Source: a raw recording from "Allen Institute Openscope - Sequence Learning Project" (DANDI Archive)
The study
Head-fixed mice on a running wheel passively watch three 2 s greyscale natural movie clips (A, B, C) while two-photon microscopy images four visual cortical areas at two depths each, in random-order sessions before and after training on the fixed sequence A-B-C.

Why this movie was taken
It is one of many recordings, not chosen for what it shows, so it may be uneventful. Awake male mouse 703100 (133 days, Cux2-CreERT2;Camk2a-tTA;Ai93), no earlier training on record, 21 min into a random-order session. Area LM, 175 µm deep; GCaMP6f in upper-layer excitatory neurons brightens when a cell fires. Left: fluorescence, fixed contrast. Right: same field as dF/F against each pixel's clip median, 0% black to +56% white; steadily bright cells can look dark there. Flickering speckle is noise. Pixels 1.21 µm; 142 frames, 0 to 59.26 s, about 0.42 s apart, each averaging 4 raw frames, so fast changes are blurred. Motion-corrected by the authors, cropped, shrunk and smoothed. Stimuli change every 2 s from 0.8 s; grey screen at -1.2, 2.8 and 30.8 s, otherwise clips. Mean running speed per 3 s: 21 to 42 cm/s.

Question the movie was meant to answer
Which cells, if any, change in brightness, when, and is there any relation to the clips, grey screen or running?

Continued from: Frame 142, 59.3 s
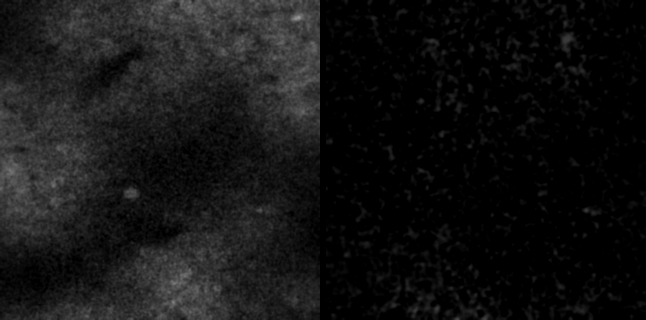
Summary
Layer 2/3 excitatory neurons in LM receive visual input and recurrent excitation. Their spikes admit calcium, which GCaMP6f reports with a decay that outlasts each burst. Activity here was sparse and moved between cells, but not at random: each clip replayed its own sequence. In clip A a lower neuron fired near 0.5 s and the cell beside the lower vessel-like band near 1 s. In clip B another lower neuron fired near 1.2 s, with others following up to the clip's end, as at 10.1 to 10.9 and 21.9 to 22.7 s. Clip C recruited a third set, as after 12.8 and 46.8 s. Some cells joined almost every showing and others only a few, so timing was steadier than strength, as reported in V1 (PMC8397750). Neuropil rose by a few percent with most clips, soon after onset in A and C and later in B, and stayed low on grey. Two signals ignored this pattern: the central neuron's bursts (before 0.0 s and from 32.4 s), with calcium declining over several seconds, and slow changes in the edge body.

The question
Yes for the clips. Activity across cells alone assigned all 27 complete clip showings to the correct clip, against at most 18 when labels were shuffled; 38 of 129 active spots, some perhaps sharing a cell, repeated with their clip better than for every shifted schedule (about 4 expected). On grey, activity and neuropil were lowest, about 1.4 active spots against 3.5 to 5.5 during clips, with only three grey periods. Running never stopped and its 3 s means did not track activity, so its effect is untested. It is not required for clip-locked responses: in another, stationary mouse, LM activity identified all 20 clip showings tested. The quiet spells at 17.7 to 20.2 s and elsewhere show that response strength also varies, perhaps with arousal.

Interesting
1. The cell beside the lower vessel-like band answered all nine showings of A, 0.9 to 1.4 s in, and none of B, C or grey, while its size varied about fourfold. It probably signals one image or motion feature in A. The selectivity is near certain, the feature unknown. Show A's frames scrambled, reversed or masked, and see which the response follows.

2. A neuron near the upper dark band and an edge process peak about 2.1 s after B begins, whether A, B or grey comes next (10.9, 21.0 and 30.7 s). They probably report B's last images after a delay, or B's end. Confidence is moderate, since late B responses weaken. Cut B short or freeze its last frame.

3. The central neuron was bursting on grey at 0.0 s, began again 1.6 s into grey at 32.4 s, and showed only a small rebound late in the intervening grey. What looks like the same cell, in a recording two days later, burst about 1 s into one grey period but not into three later ones. It may be released by blank screens or fire spontaneously. Confidence is low. Average it over many grey periods, split by the preceding clip.

